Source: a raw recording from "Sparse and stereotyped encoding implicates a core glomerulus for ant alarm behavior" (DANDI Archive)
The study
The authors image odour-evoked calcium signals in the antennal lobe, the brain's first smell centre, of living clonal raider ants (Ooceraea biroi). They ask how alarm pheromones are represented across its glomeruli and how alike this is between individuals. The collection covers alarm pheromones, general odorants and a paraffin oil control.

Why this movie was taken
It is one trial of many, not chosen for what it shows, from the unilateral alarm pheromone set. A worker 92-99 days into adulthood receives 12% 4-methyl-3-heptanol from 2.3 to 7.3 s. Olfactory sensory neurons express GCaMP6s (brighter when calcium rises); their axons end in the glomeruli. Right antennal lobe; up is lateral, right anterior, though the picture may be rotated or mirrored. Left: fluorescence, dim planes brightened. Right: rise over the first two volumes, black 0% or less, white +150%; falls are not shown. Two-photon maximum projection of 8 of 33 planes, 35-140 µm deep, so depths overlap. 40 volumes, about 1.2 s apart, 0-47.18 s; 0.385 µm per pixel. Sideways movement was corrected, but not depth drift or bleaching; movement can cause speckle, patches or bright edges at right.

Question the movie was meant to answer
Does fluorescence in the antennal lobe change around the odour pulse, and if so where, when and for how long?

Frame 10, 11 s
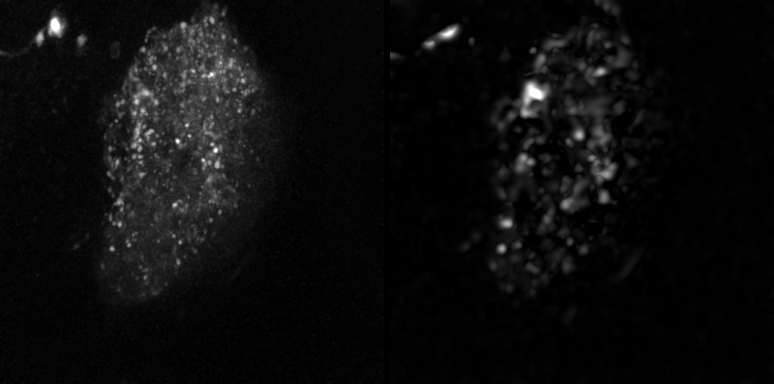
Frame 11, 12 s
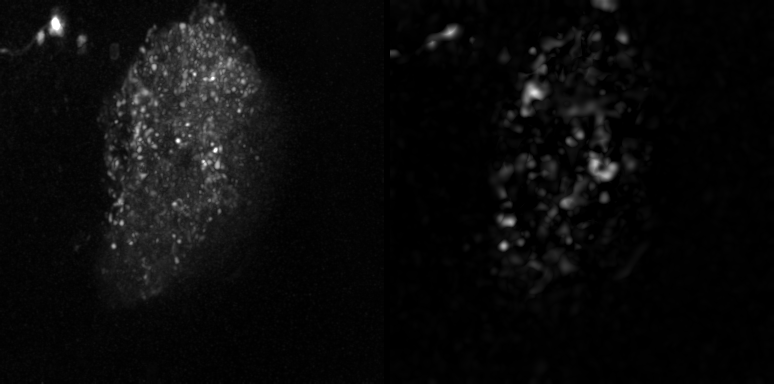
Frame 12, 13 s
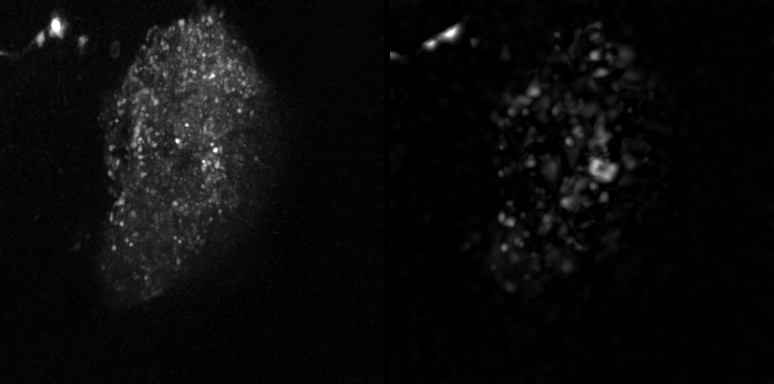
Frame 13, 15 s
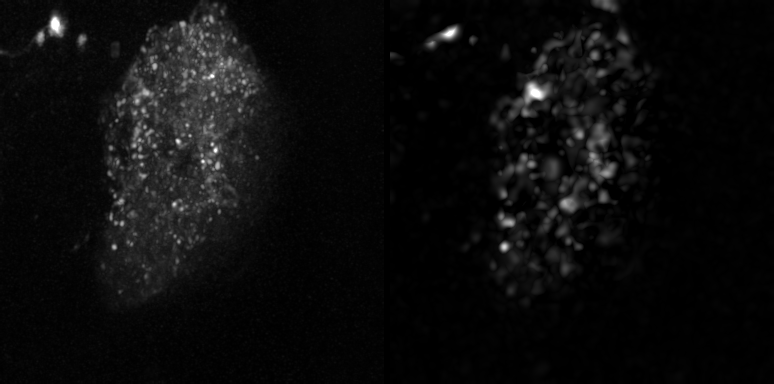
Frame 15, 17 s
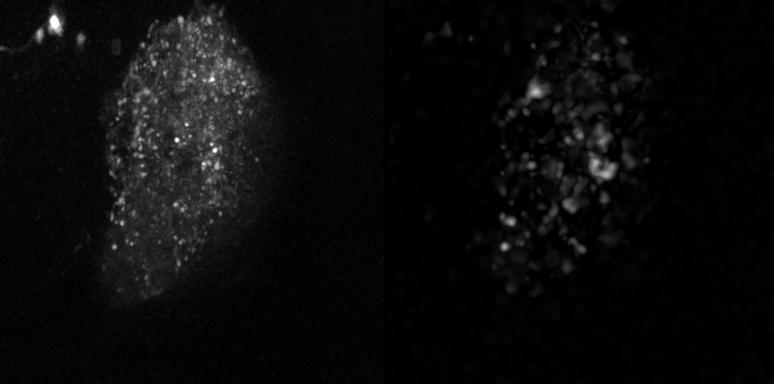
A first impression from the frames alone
One glomerulus-sized site starts to rise only after the pheromone valve closes, then decays over about 30 s. The frames show a curved cluster appearing at about 10 s, strengthening at 12-13 s and remaining a recognisable crescent at 17-21, 25, 28 and 30 s, when many other rises have faded. It then weakens toward the end. The notes put its average rise near 50% at 13 s, about half that at 38 s and a quarter at 47 s, and report the same onset and shape in a second trial of this odour in this ant. GCaMP6s can report calcium within a volume or two, so a start 6-7 s after valve opening needs explaining. Slow odour arrival, slow calcium build-up in terminals, prolonged receptor activation or an off-response could each do it. Tissue position visibly beads and reshapes the site, so its exact onset is uncertain.

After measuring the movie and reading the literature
Late pheromone response, probably slow odour delivery
In both opened trials of one ant, a small spot in the ant's smell centre brightens mainly after the recorded end of the alarm-pheromone pulse and fades over tens of seconds; slow odour delivery and slow calcium signals are the likeliest reason, but the cause was not tested.

What could not be tested comes first: odour timing at the antenna, paraffin oil, other pulse lengths and the raw planes were not available. The late signal is seen; its cause is inferred.

Ant smell neurons end in small balls of nerve endings, the glomeruli. In 2 of 2 opened trials of this ant with this pheromone, one glomerulus-sized site rises mainly after the recorded closure at 7.3 s. Its surround-corrected onset, half-rise and peak fall at 9.7, 10.9 and 13.3 s in both. Left-panel brightness rises and returns while the lobe dims slightly. A mask drawn only from the repeat recovers the step here. Another pheromone gives no clear step there, 0 of 1, although depth match is untested.

Some measurements weaken the first reading. A disc not chosen for lateness moves onset one volume earlier, and one limb crosses 20% of its peak at frame 4. The peaks of the two trials lie 4 um apart, and their local shape match is no better than some displaced windows. Tissue moves, mostly before the step. The displayed maximum over eight planes can inflate or reshape the site. It is unlikely to place a step at the same volume twice, but only the raw planes could exclude this.

Is the site specially late? My first comparison had selected late sites. A less biased list, filtered after the fact for steadiness and left-panel brightening, finds 16 sites: 12 reach half-rise at frame 8 or later, only 6 reach 20% that late, and 3 begin at frame 3. Seven come from one ant given 4-methyl-3-hexanol, where onsets begin at 6.0 s. In one of two other ants given heptanol, two compact sites begin at 8.5 and 9.7 s. So late half-rise is common among these sites, while onset after closure is not the rule. Early patches in this ant look like movement, but that is unproven.

The best account, about 65%, is an ordinary excitatory response delayed by odour delivery and prolonged by washout and calcium dynamics. The nearest paper opened, PMC11265976, uses frames 1-5 as baseline because responses were typically not yet detected, takes the peak over frames 9-14, and describes a 3 s valve delay. The crescent peaks inside that window. The hexanol site at 6.0 s shows that common rig delay cannot explain all of it. An intrinsically slow site (17%), depth drift (10%) and an off-response (7%) remain.

The source paper could not be opened. It probably plots this class of response. What is left as new is a site latency in one ant, two trials.

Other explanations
(1) Intrinsically slow site with prompt odour: 17%. For: sites within rec_16003419 differ in half-rise (frames 7-13); early sites exist in the two trials of this ant, notably the marginal patch (onset frame 4 in the main movie, frame 6 in the repeat; left gain about 1.5-1.6). If that patch is a true odour response, odour arrived seconds before the crescent and this rival gains. Against: the patch fluctuates strongly (main 37-128% between volumes), starts at different volumes in the two trials, and appears with the other odour too, which fits movement; this is not proven. (2) Depth drift or swelling entering the planes: 10%. For: image correlation falls, the two peaks are 4 um apart, shape correlation is not specific, and most sites in these movies are jittery. Against: in 2 of 2 trials the step falls at the same place within 4 um and at the same frame, left brightness rises and returns, and the repeat's site is its lobe's largest step. (3) Off-response to odour end: 7%. For: the step follows nominal closure. Against: no preceding dip at left; one pulse length cannot separate it from delay. (4) Spontaneous event or display effect: 1%.

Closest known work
Nearest opened: PMC11265976: same line, laboratory and approach, 4-methyl-3-heptanol included, time series of identified glomeruli, peak window frames 9-14. Differs: other ants, ages and concentrations; the passages read do not discuss onset after valve closure, and report a dynamics change only for 3-hexanone in PGb. What is left as new: only the site-level latency in this ant, 2 of 2 trials, of unknown cause. PMC5960692 (passages opened): odour-specific post-odour calcium patterns in Drosophila ORN axons; in most glomeruli positive responses fall rapidly after offset, unlike here. PMC13733831 (abstract opened): spontaneous activity in pupal ant OSNs, not odour responses. PMC9941220 (search opening only): identifies the alarm pheromone. PMC6147046 (search abstract only): Drosophila ORN spikes follow odour arrival within milliseconds.

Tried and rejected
Withdrawn: 'most other responding spots are late', since a check selected for lateness; the less biased count is in a check. Withdrawn: shape identity between trials as evidence, since displaced windows correlate as well (max 0.76 against 0.68) and windows of the other-odour movie reach 0.74. The whole-lobe step correlation between the two heptanol trials is 0.51, but 0.26 without the crescent, no better than with the other odour (0.25), so reproducibility is specific to the crescent. The marginal patch was not accepted as a marker of odour arrival, but is not disproved. An early patch in rec_15991770 at (235,193) is steady from frame 3 (jitter 0.11) and unexplained. rec_15993948 has no clear compact late site (largest 7.5 robust SD). Sideways shift does not explain the step by timing. PROJECTION: both panels are maxima over 8 planes with dF/F against only two volumes. The maximum inflates amplitude, can switch planes when tissue moves, and can bead or reshape the site; it could make the early plateau and the crescent outline. It is an unlikely, though not excluded, source of a step at the same volume in 2 of 2 trials.

